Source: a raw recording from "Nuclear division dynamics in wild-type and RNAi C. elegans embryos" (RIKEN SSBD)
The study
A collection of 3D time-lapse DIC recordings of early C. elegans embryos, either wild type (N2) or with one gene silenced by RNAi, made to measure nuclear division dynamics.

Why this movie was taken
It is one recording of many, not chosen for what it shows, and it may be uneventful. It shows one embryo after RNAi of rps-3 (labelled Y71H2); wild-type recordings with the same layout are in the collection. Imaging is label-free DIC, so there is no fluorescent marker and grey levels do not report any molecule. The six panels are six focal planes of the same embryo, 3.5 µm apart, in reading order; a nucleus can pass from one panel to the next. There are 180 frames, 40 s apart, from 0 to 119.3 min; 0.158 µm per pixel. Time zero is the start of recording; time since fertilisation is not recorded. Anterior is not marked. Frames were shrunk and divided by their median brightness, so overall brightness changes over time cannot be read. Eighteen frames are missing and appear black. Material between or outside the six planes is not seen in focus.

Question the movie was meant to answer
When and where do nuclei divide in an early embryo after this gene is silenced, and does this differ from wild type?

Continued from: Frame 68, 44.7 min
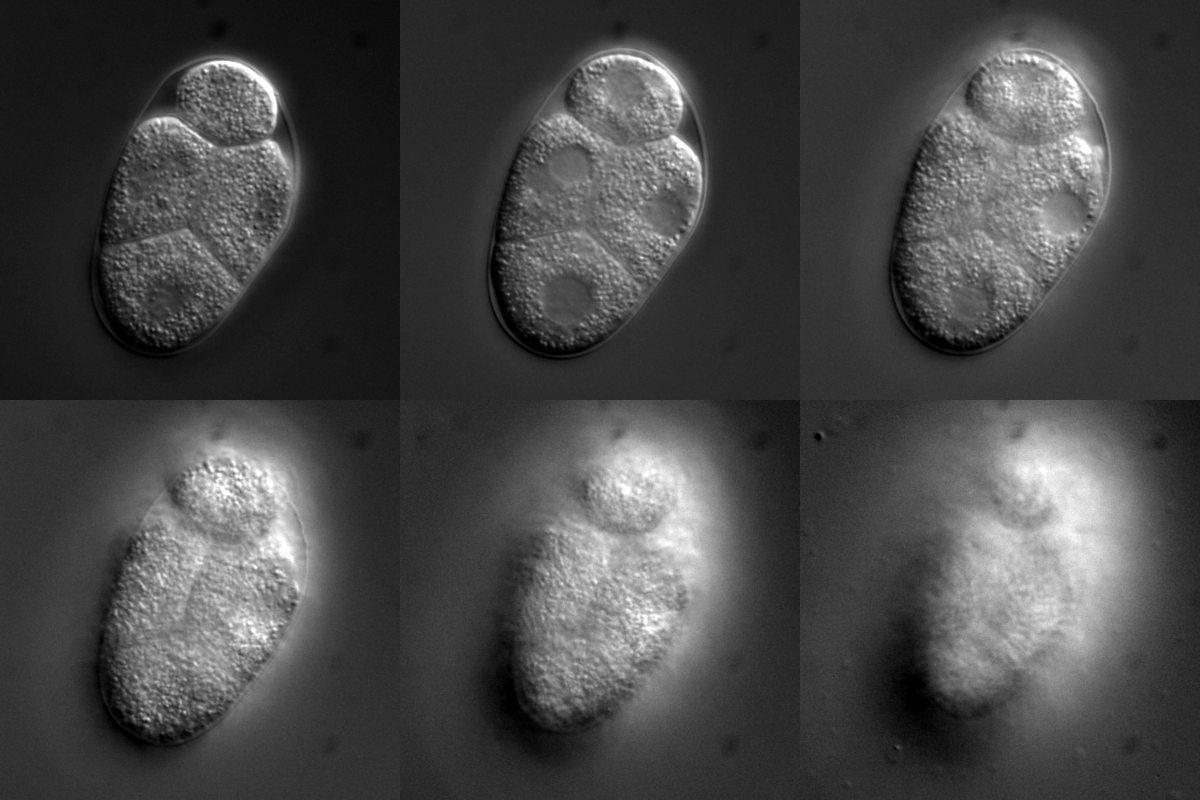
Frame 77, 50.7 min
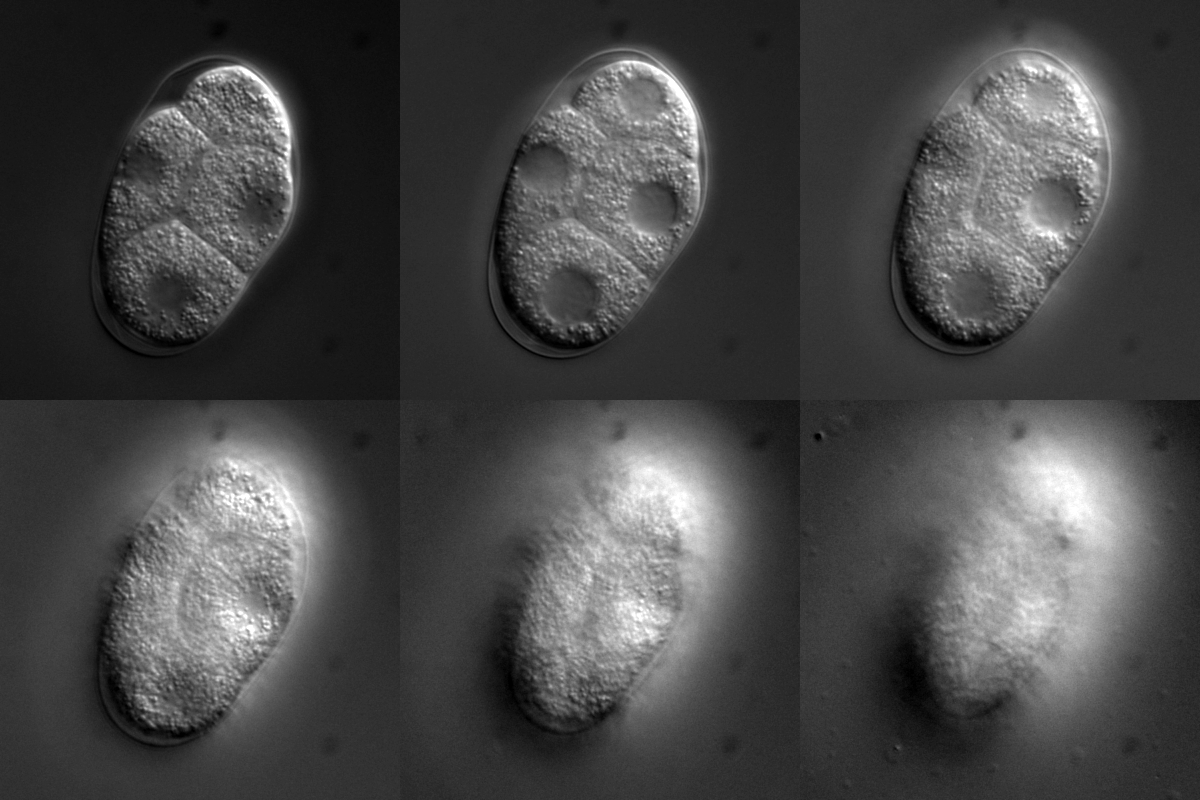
The four cells remain in interphase, probably nearing mitosis, while their nuclei finish growing and P2 packs against its neighbours. ABp's nucleus enlarges and moves inward from the flank, whereas EMS's shifts outward toward the opposite flank; microtubules probably position both. ABa's nucleus stays large and round. P2's nucleus, only a vague patch until 48.0 min, has a sharp, smaller outline by 50.7 min, so it was rebuilding late or has moved into focus.

P2 stops being a rounded cap: from 48.0 min its contacts broaden and it fills the flank cleft beside ABp, probably as its cortex softens and adhesion increases. As it spreads, ABa draws away from the anterior shell, suggesting the whole cell group slides posteriorly. In wild type, P2's contacts carry Notch signals to ABp and Wnt signals to EMS, but no signalling is visible here.

About 14 min after AB's anaphase, neither daughter shows envelope breakdown. That alone does not establish slowing from rps-3 RNAi.

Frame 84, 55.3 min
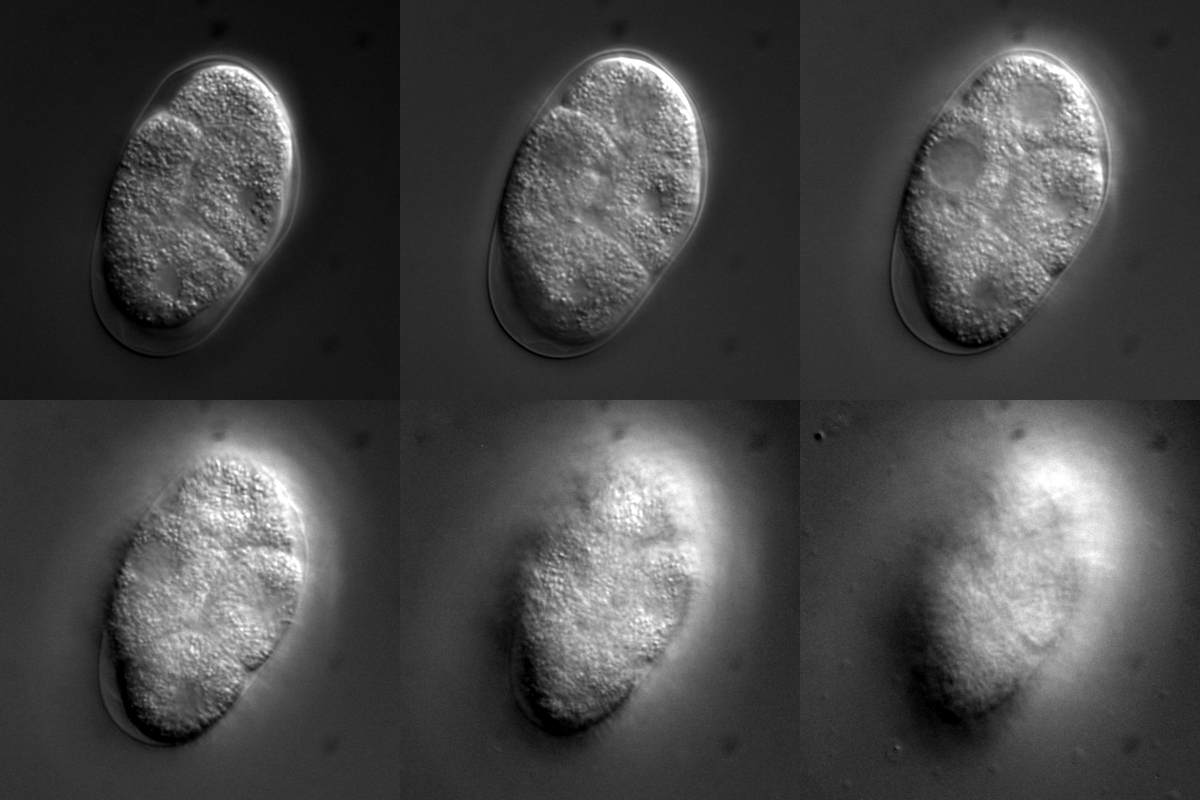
ABa and ABp have entered mitosis nearly together, while EMS still holds its nucleus. ABa's nucleus shrinks and loses contrast from 52.0 min, becoming a small, poorly bounded clear patch by 54.0 min. ABp's fades over the same period, so both envelopes probably broke down around 52–54 min, some 18 min after AB's. EMS's nucleus remains sharply outlined at 55.3 min and P2's is still a faint round area, matching the wild-type order in which AB descendants lead.

The remaining clear patch in ABa recurs through several planes at 55.3 min. This suggests a spindle pointing into the depth of the embryo, close to wild type's left-right orientation, but no separated chromosomes or furrow are visible.

Between 54.0 and 55.3 min the cells shift abruptly: EMS's nucleus sinks one plane, ABa withdraws further from the anterior shell, and clefts open around the AB cells in deeper planes. Mitotic rounding or spindle lengthening along depth probably drives this. No rps-3 defect is evident.

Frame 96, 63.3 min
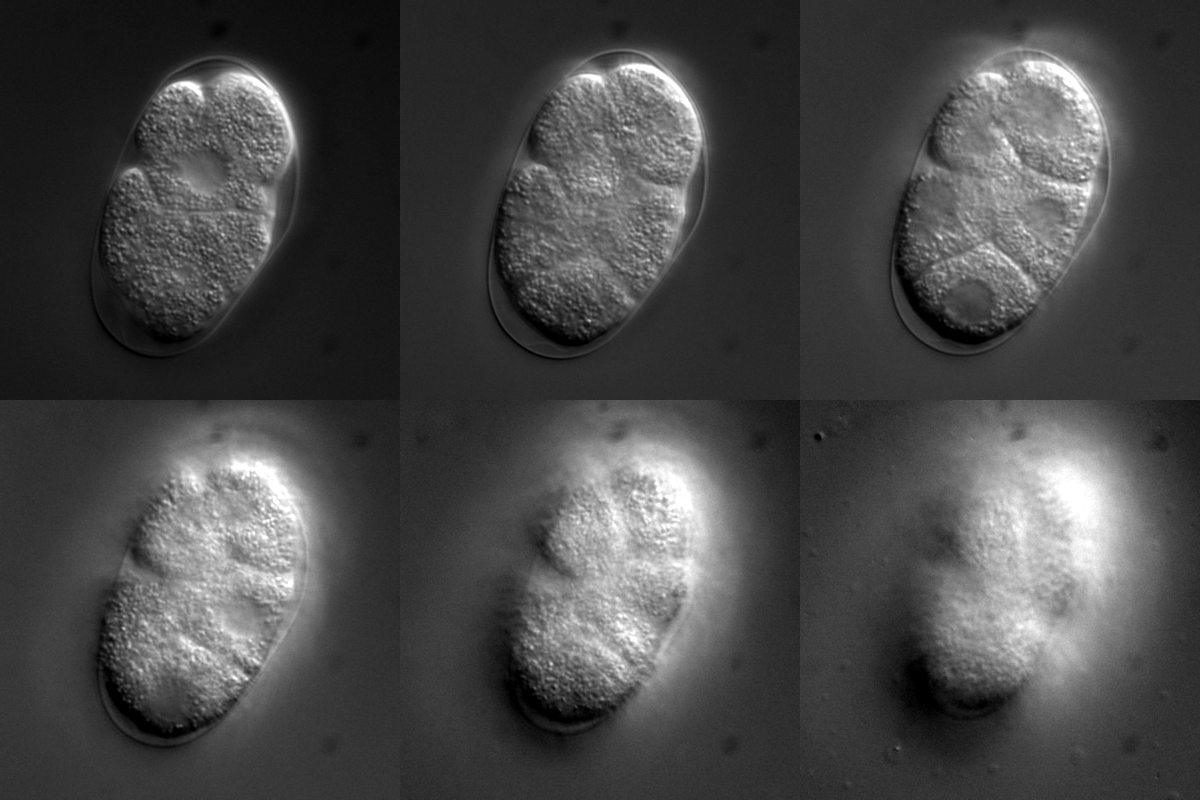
The embryo has completed another round of divisions, with the AB daughters first and then EMS, giving an arrangement consistent with seven cells. By 58.0 min ABa and ABp have each left a daughter with a newly formed nucleus in the middle planes. The sister cells probably lie at other depths, as expected from spindles aligned with depth, though I cannot trace every sister.

EMS's sharp nucleus is lost between 55.3 and 56.7 min, indicating envelope breakdown. EMS then bulges into a large rounded cell through 59.3 min, and by 62.0 min a deep cleft crosses it, separating a posterior daughter beside P2 (probably E) from an anterior one (MS). In wild type, Wnt signalling from P2 orients this division and specifies E; here only the orientation is visible.

P2 remains undivided. Its clear area is sharply outlined at 58.0 min but broader and blurred by 63.3 min, so it is probably entering mitosis. Meanwhile the AB daughters' nuclei enlarge and their boundaries straighten. The order AB, EMS, then P2 gives no sign of an rps-3 defect.

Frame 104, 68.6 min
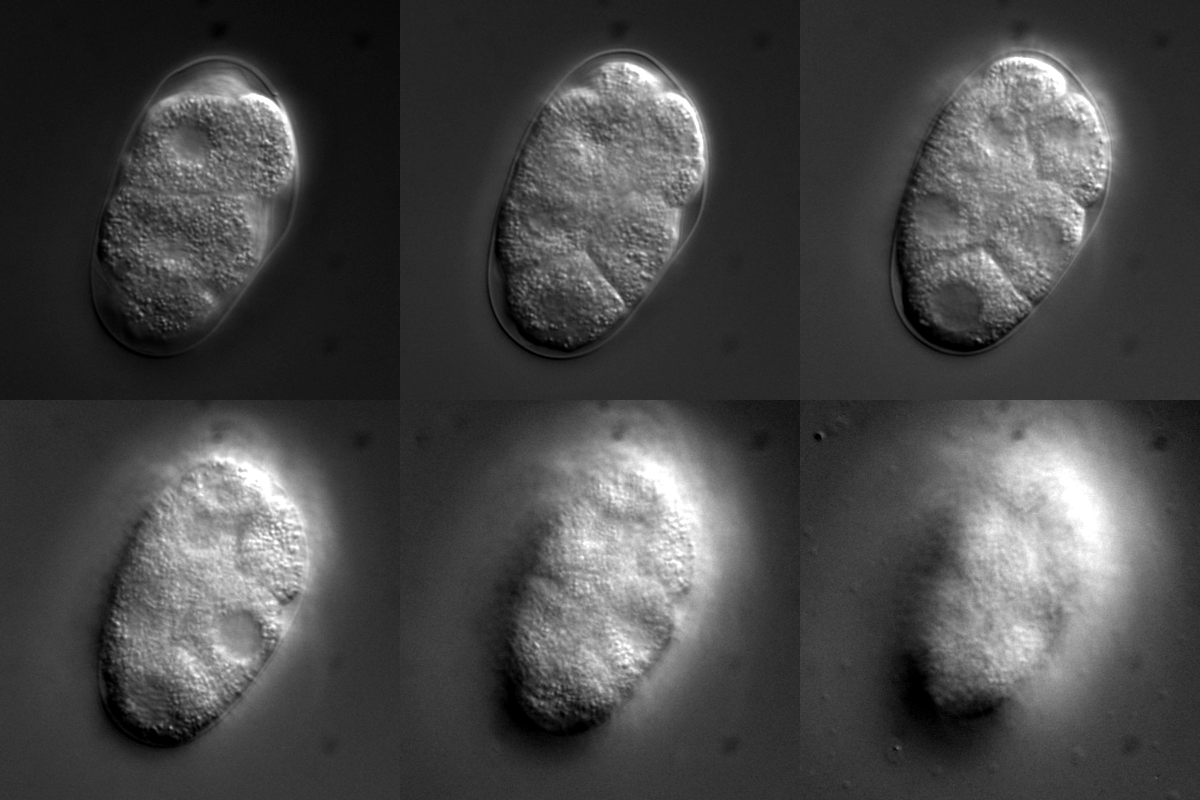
P2 has gone through mitosis and divided, completing an eight-cell embryo, while the other cells are mainly in interphase. P2's nucleus, at the broad posterior end, loses its outline between 62.0 and 63.3 min and its clear area stretches obliquely by 64.7 min. By 66.0 min a small rounded cell has pinched off at the posterior tip, and by 67–69 min nuclei lie in this cell and in its neighbour on the ABp side. In wild type P2 produces P3 and C, so the tip cell beside E is probably P3 and the ABp-side cell probably C. P2's breakdown follows EMS's by about 6 min, keeping the wild-type order.

The tip cell fills the posterior gap in the middle planes while the upper cells draw back from the shell there. In the first plane one cell's nucleus, probably of an ABp daughter, moves from near the anterior boundary of its cell toward the posterior, probably carried by both microtubules and cell movement.

E's nucleus becomes distinct beside P3, and MS's sharpens on the same flank nearer the anterior. The AB daughter at the anterior tip keeps a large, sharp nucleus in the third plane, so the next AB round has not begun. No clear rps-3 defect appears.

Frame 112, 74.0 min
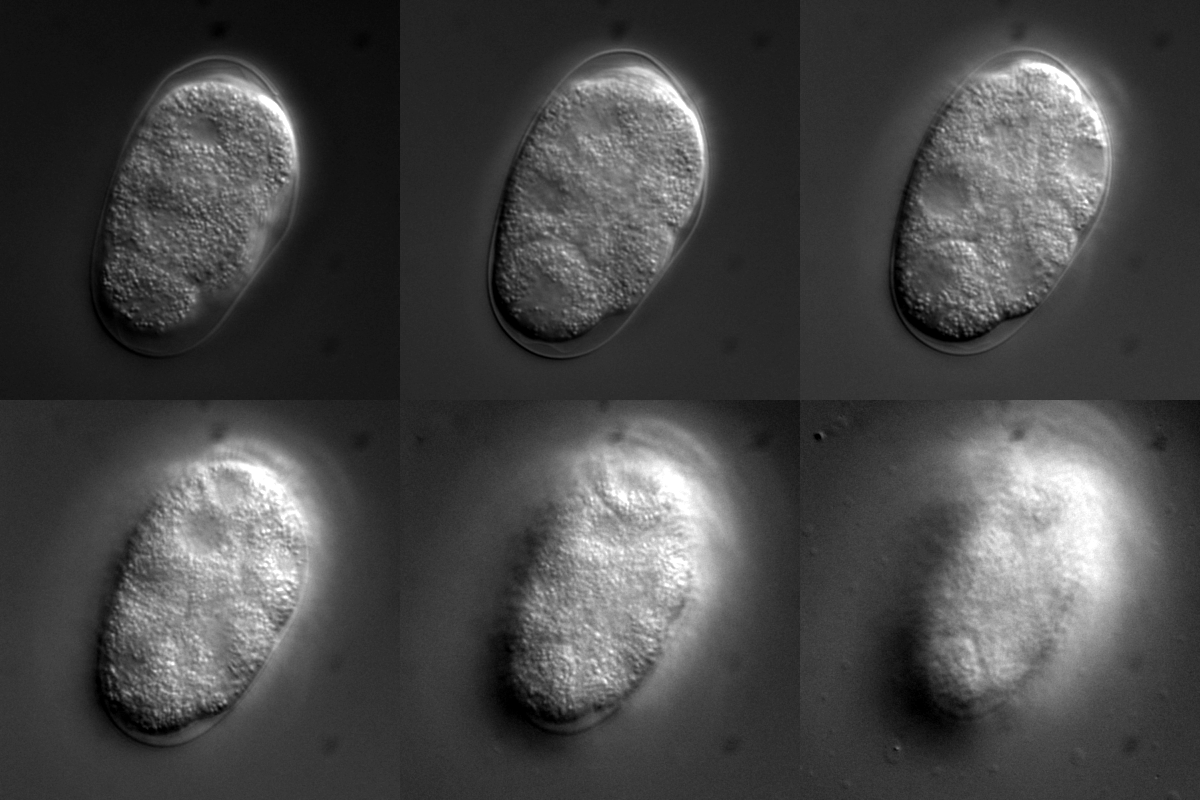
The AB daughters have entered mitosis, beginning at the anterior tip. The large, sharp nucleus of the anterior-tip cell, a daughter of ABa, fades around 71 min, and by 73.3 min only a diffuse clear patch remains in a rounded cell, so its envelope probably broke down at 71–72 min.

The flank nucleus beside it, probably an ABp daughter's, also disappears by about 73 min, and the nucleus of the upper ABp-side cell in the first plane shrinks to a faint patch by 74.0 min. These breakdowns come about 19–20 min after those of ABa and ABp, as expected for one synchronous AB round spreading over a few minutes.

The slower, P1-derived cells remain in interphase. The nucleus on the opposite flank in the third plane, probably MS's, persists, as do those near the posterior end, probably of E and C. This lag matches wild type, where AB descendants cycle faster.

The upper cells advance a little into the posterior gap while a gap opens beside the rounded anterior cell, suggesting that the cell mass shifts posteriorly as the AB cells round. No furrow is visible yet.

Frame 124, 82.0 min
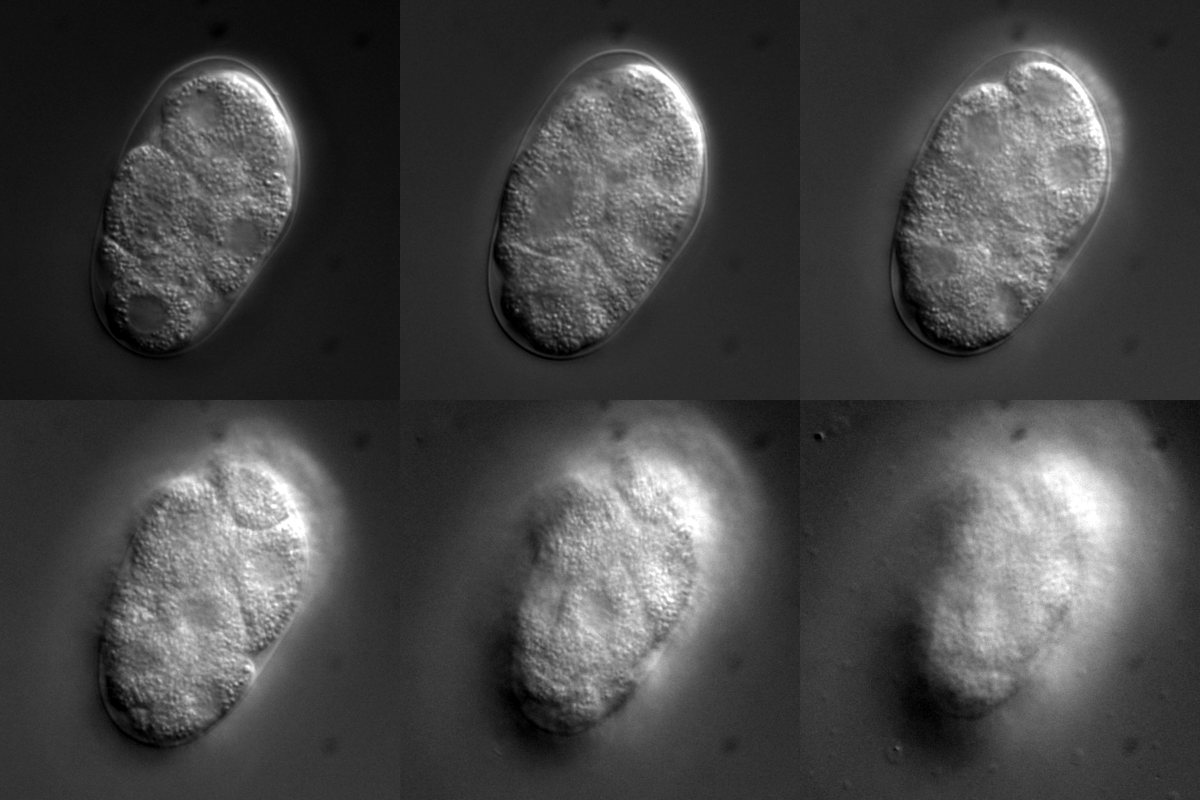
The AB-derived cells have finished dividing and are back in interphase. A dip in the posterior surface of the upper cells at 75.3 min becomes clefts around rounded cells by 78.0 min. The upper and flank cells then already hold new nuclei, which stay visible as the clefts partly flatten, probably because cortical tension falls and adhesion broadens their contacts. In the fourth plane the small cell at the posterior tip, probably P3, becomes clearly outlined.

The rounded anterior-tip cell, a daughter of ABa, is undivided at 75.3 min. By 77–78 min nuclei appear at the anterior tip in the first plane and beside the flank in the third. These are probably its daughters, separated in depth.

MS now enters mitosis: its nucleus, sharp on the flank in the second plane at 79.3 min, blurs at 80.6 min and is a broad, diffuse patch by 82.0 min. This is about 24 min after EMS breakdown and about 9 min behind the AB round, consistent with the slower MS cycle. E's nucleus, nearer the posterior end, is still recognisable. Division continues without arrest.

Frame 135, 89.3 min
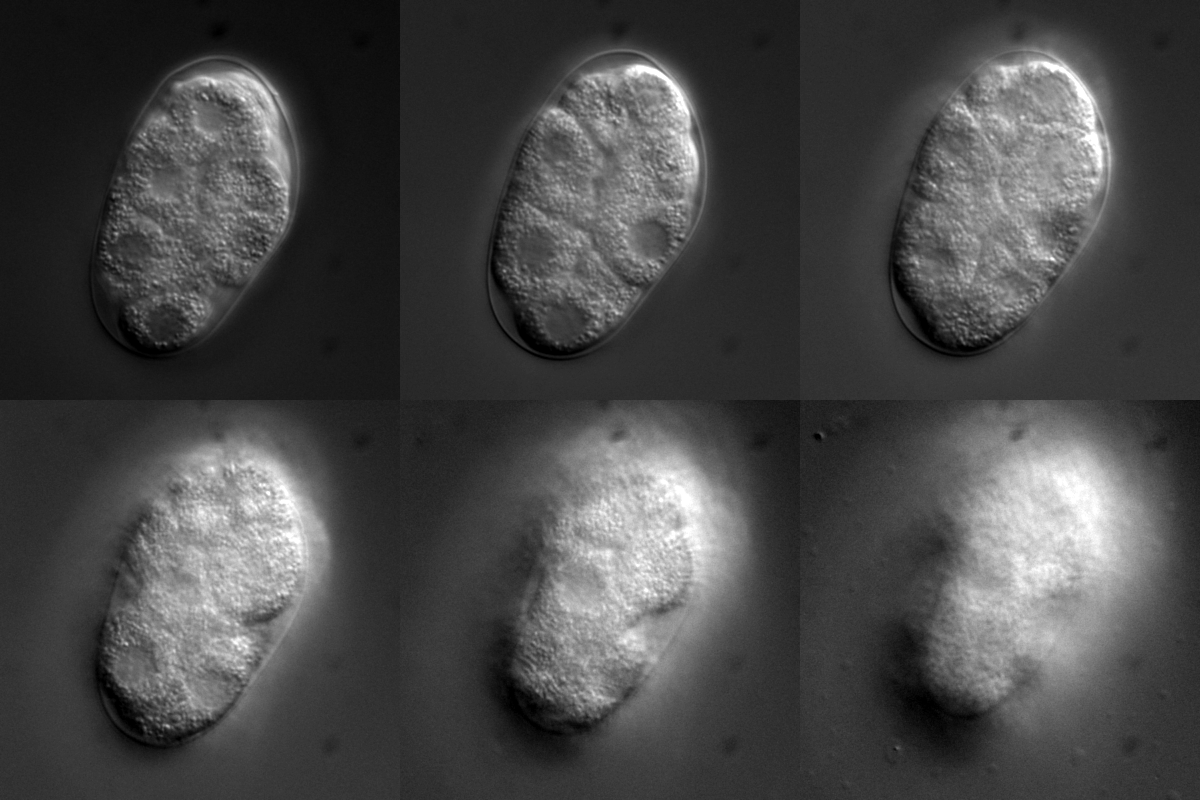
MS has divided, and its probable daughters are rebuilding nuclei. Its diffuse patch gives no nuclear outline at 83.3 min; by 84.6 min a deep flank cleft cuts in at the patch's level, and a boundary extends inward by 85.3 min. By 89.3 min nuclei lie on both sides of the boundary, matching wild-type MS's anterior-posterior division, though neighbouring cells could account for one nucleus. E follows closely: its nucleus, on the same flank nearer the posterior end, is visible at 83.3 min and gone by 84.7 min, and a second notch then separates a rounded cell from those behind it. E's own cleavage plane is not resolved. The flank clefts then shallow as contacts broaden, probably as cortical tension falls.

Between 83.3 and 85.3 min the nucleus of an AB-derived flank cell passes from the first plane into the second, and the anterior-tip nucleus later reaches the second plane too, both large and sharp. The shell's outline barely changes, so division probably pushed cells deeper, although focus drift is possible.

In the third plane, a nucleus on the posterior flank opposite E blurs from about 88 min. Its position suggests C starting mitosis, about 25 min after P2. No clear rps-3 defect appears.

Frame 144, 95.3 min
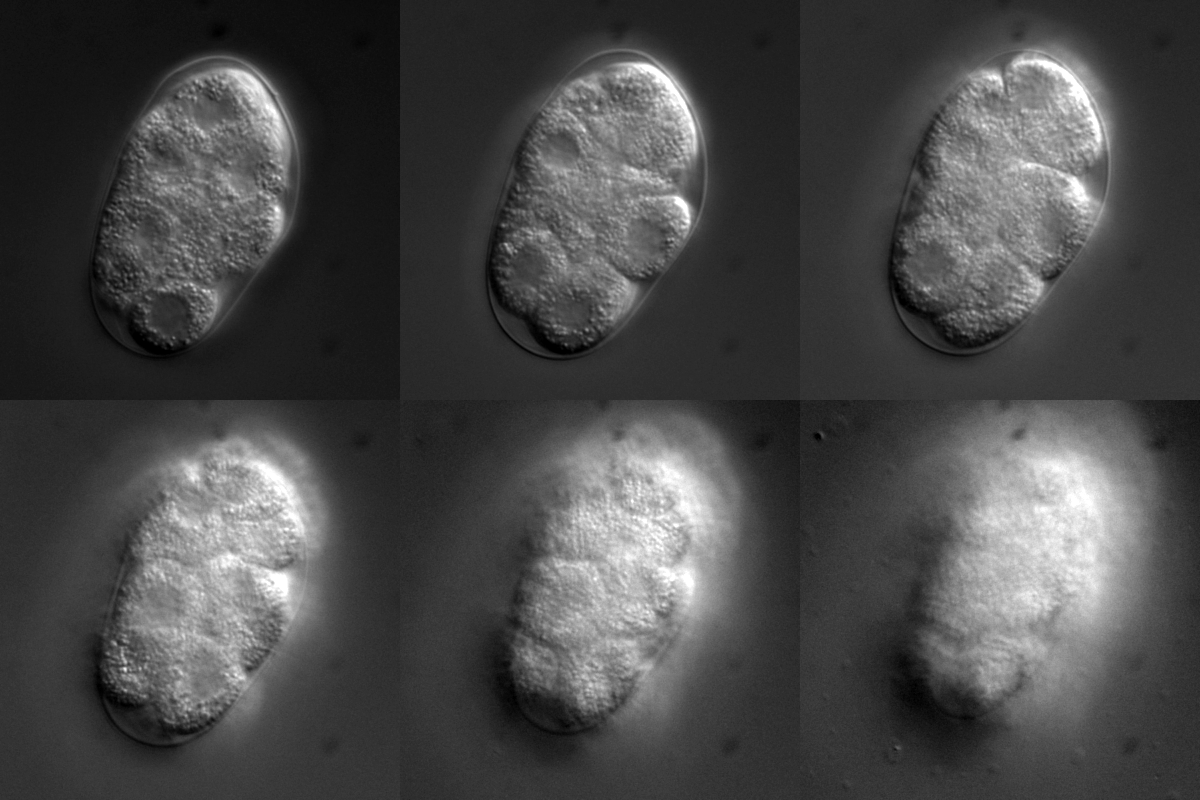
A posterior cell, probably C, completes mitosis with cortical rounding and furrowing at the posterior end. The posterior flank cell whose nucleus had already blurred sits in the region where a notch opens at the posterior tip by 92.0 min and deepens into a cleft through 94.6 min. A second cleft cuts in from the flank, and by 93.3 min it separates this region from the AB-derived cell in front. A new boundary also crosses the posterior cells in the second plane by 94.6 min, with another nucleus visible nearby in the first, though sister pairs cannot be traced and P3 may contribute.

The AB-derived cells are still in interphase but nearing division. The flank cell in front of the cleft bulges outward but keeps its nucleus. The anterior-tip cell also rounds up with its nucleus intact, and the nucleus beside it sharpens by 92.0 min. About 23 min have passed since the AB daughters lost their envelopes, so the AB cycle is lengthening, as it does in wild type. Asynchrony therefore persists, with no sign of arrest.

